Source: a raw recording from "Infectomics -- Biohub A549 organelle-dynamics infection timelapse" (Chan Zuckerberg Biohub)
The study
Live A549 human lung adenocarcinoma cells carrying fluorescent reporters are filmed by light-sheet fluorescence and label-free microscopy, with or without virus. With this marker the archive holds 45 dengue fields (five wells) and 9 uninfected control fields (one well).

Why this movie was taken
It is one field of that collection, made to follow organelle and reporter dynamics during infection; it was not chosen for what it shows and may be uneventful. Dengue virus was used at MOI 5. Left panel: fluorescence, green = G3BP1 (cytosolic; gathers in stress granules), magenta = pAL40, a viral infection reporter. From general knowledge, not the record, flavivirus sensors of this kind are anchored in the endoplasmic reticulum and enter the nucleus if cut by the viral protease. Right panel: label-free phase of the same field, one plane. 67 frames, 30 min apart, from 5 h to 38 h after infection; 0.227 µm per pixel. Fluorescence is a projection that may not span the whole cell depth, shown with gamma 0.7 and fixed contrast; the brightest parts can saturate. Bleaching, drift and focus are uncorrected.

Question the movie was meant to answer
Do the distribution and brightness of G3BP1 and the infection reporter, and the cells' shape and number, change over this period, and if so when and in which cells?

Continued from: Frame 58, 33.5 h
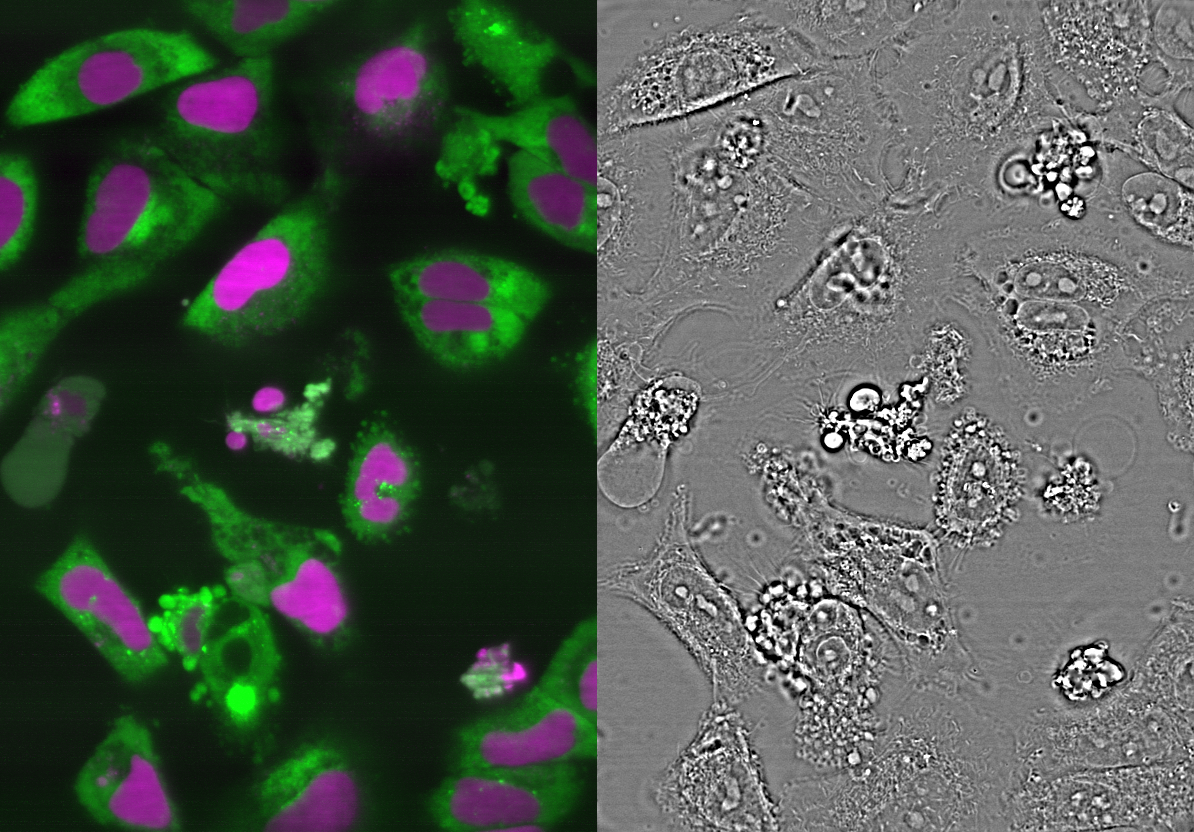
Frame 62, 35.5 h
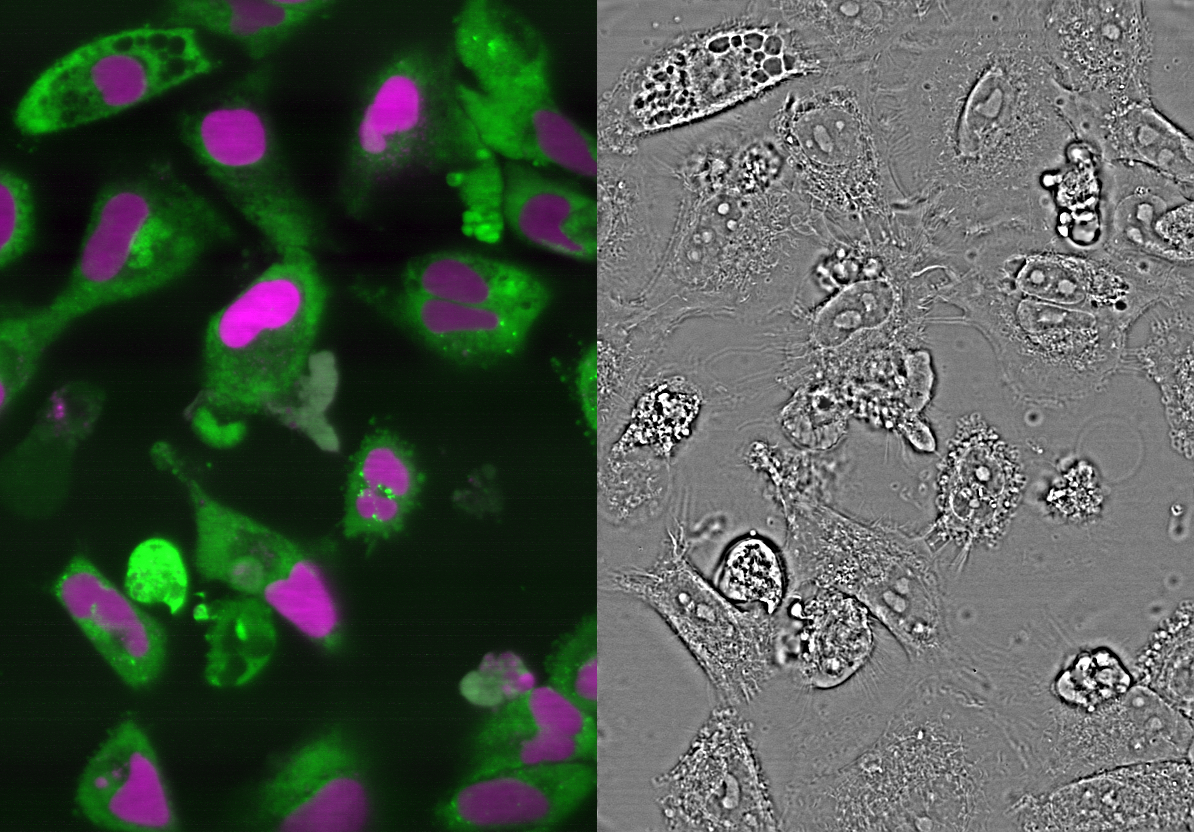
Dying A549 cells now move from collapse to loss of membrane integrity, while a pAL40-dark cell joins them. The G3BP1-rich survivor compacts into a blebbed ball by 34 h, then smooths and becomes mottled by 35.5 h. Its dark-nucleus neighbour, probably a daughter of the 27 h division, blebs from 34 h and abruptly shrinks between 35 and 35.5 h, again without a filled nucleus. The central corpse loses its large pAL40 sphere between 34.5 and 35 h as its G3BP1 fades, probably through secondary rupture. The bright cell above crawls onto it, forming a G3BP1-rich crescent at the contact by 35.5 h; this could be a ruffle or attempted engulfment, but uptake is not shown.

The upper-left cell swells with large G3BP1-free vacuoles yet keeps nuclear pAL40, whereas vacuoles below the central pair clear by 34.5 h, again showing reversibility. The detached foci-bearing cell survives, but its nuclear lobes pinch apart around persistent G3BP1 foci, possibly early nuclear damage.

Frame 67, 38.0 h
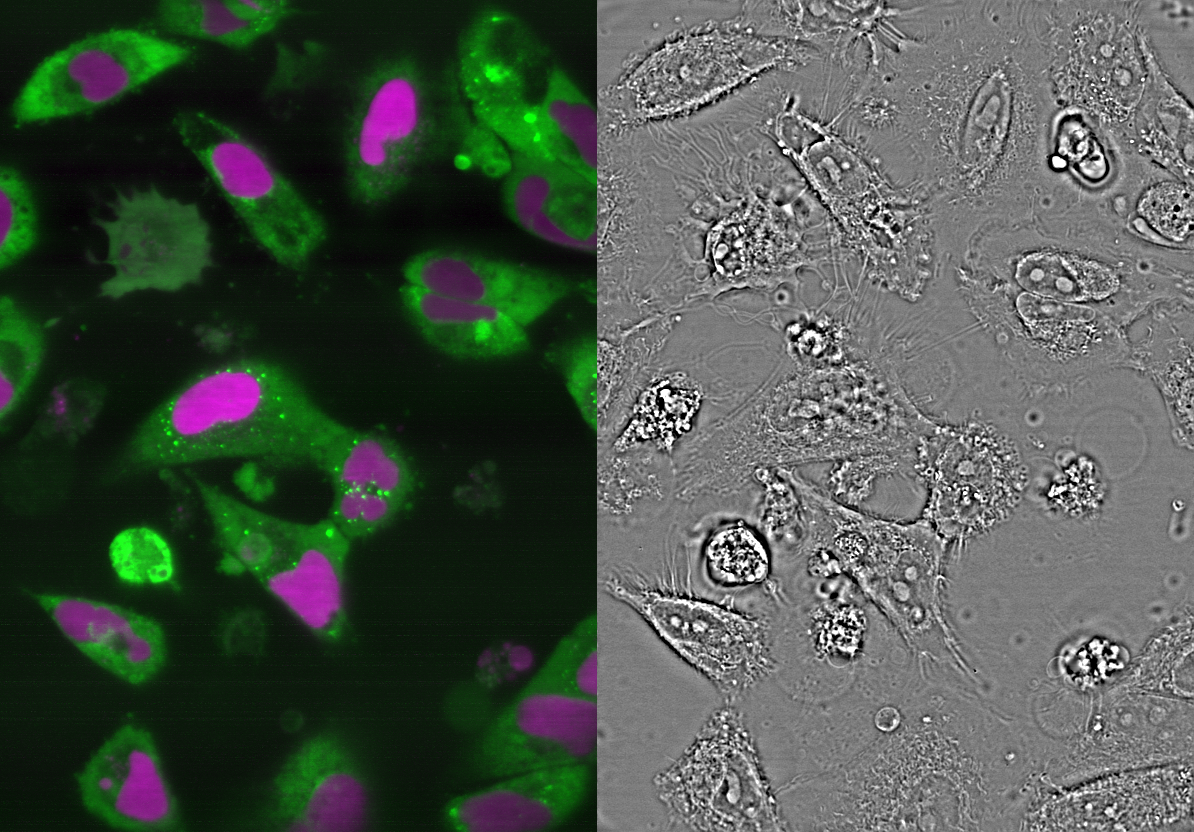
A new wave of probable stress granules forms as the film ends. The left upper-island cell scatters a few small G3BP1 foci at 36 h. The bright cell that crawled onto the central corpse has almost none until 37 h, then scatters fine foci around its pAL40-filled nucleus by 37.5 h and more by 38 h. Foci also appear in the triangular cell below, and larger ones in the upper-right cells. Stalled translation could explain them, but the trigger remains unproven. The pinched-nucleus cell keeps its foci and survives.

Death continues: the left upper-island cell loses its foci by 37 h as it blebs and retracts, then its nucleus shrinks and loses pAL40 into a pale cytoplasm by 38 h. Because G3BP1 dims too, lethal envelope and membrane leakage fits better than mitosis. Several corpses balloon and empty, probably by secondary rupture; the central one does so by 36 h, when the crescent vanishes, so it gives no evidence of engulfment.

The upper-left cell largely clears its vacuoles by 38 h and stays intact, so its swelling was reversible. Its pAL40-filled neighbour in the upper island instead becomes finely vacuolated from 36 h.

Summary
A549 cells carry two readouts: G3BP1, normally dissolved in cytoplasm but condensing when translation stalls, and pAL40, whose nuclear entry probably reports dengue protease activity. At 5 h G3BP1 is diffuse and pAL40 mainly cytoplasmic puncta. From about 8.5 h pAL40 fills individual nuclei, and by 14–21 h most are filled, some strongly, while a few stay dark. Several fill in interphase without dividing. In the uninfected well most nuclei stay near or below their cytoplasm in brightness for all 33 h, and dividing cells rebuild dark nuclei, so filling is tied to infection and cleavage is its likeliest cause. Filled cells keep dividing: pAL40 mixes through the mitotic cell, then returns to daughter nuclei, sometimes within one frame.

Probable stress granules appear briefly in single cells at 13–15 h, become sustained in the lower group at 18–21 h, then come and go asynchronously, with another wave at 36–38 h. Other work finds that flaviviruses restrain such granules (PMC8857493). Deaths, probably apoptotic, begin at 21.5 h and accelerate from 30 h. Cells retract, bleb and compact; several later lose G3BP1 as membranes rupture. Neither filled nuclei nor granules reliably predict death, and many intact cells remain at 38 h.

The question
Yes, with limits. Both reporters redistribute. pAL40 moves from puncta (5 h) into most nuclei (14 and 21 h) and stays there in most surviving cells (38 h). G3BP1 goes from diffuse to focal in some filled cells (21, 28.5 and 38 h). Its overall brightness falls partly because the brightest cells die, but bleaching and saturation prevent measurement. Cells round and divide chiefly before 27 h; later they vacuolate, thin or collapse, leaving corpses and gaps by 38 h. Migration through the field prevents a reliable cell count. Nuclear filling recurs in two other dengue wells, which also accumulate rounded, dying cells; three uninfected fields show neither change to a comparable extent. They come from one well and no independent viral marker is shown, so infection of any single cell stays inferred. The field jumps at 25–25.5 h, as other dengue wells do, so changes beginning then may include a handling effect.

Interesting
1. Many filled nuclei become bent or kidney-shaped around a juxtanuclear zone (14, 21, 28.5 h). In other flavivirus infections, ER replication compartments can indent nuclei. That explanation is uncertain, since lobed nuclei exist at 5 h, follow mitosis and are common in the uninfected fields. Staining dsRNA, NS3 and ER, against uninfected nuclear-shape controls, would test it.

2. Some pAL40-dark cells gather G3BP1 into one or two large masses. One broadens and dims (21–23 h); another dips at 30.5 h and returns within about an hour, perhaps by moving in depth. The masses are clear; their nature is not. They could be overexpression condensates, local thick cytoplasm or unusual stress granules. Costaining poly(A) RNA, eIF3 and Golgi, plus cycloheximide and photobleaching recovery, would discriminate.

3. Large G3BP1-free vacuoles swell and clear, as in the upper-left cell by 38 h and the right-hand pair by 33.5 h, while another vacuolated, pAL40-dark cell dies by 31 h. Reversibility is fairly certain. Similar vacuoles appear in another dengue well but were not seen in the uninfected frames checked, which suggests, without proving, a link to infection. Dextran uptake, LAMP1 labelling and PIKfyve activity assays could identify their origin.

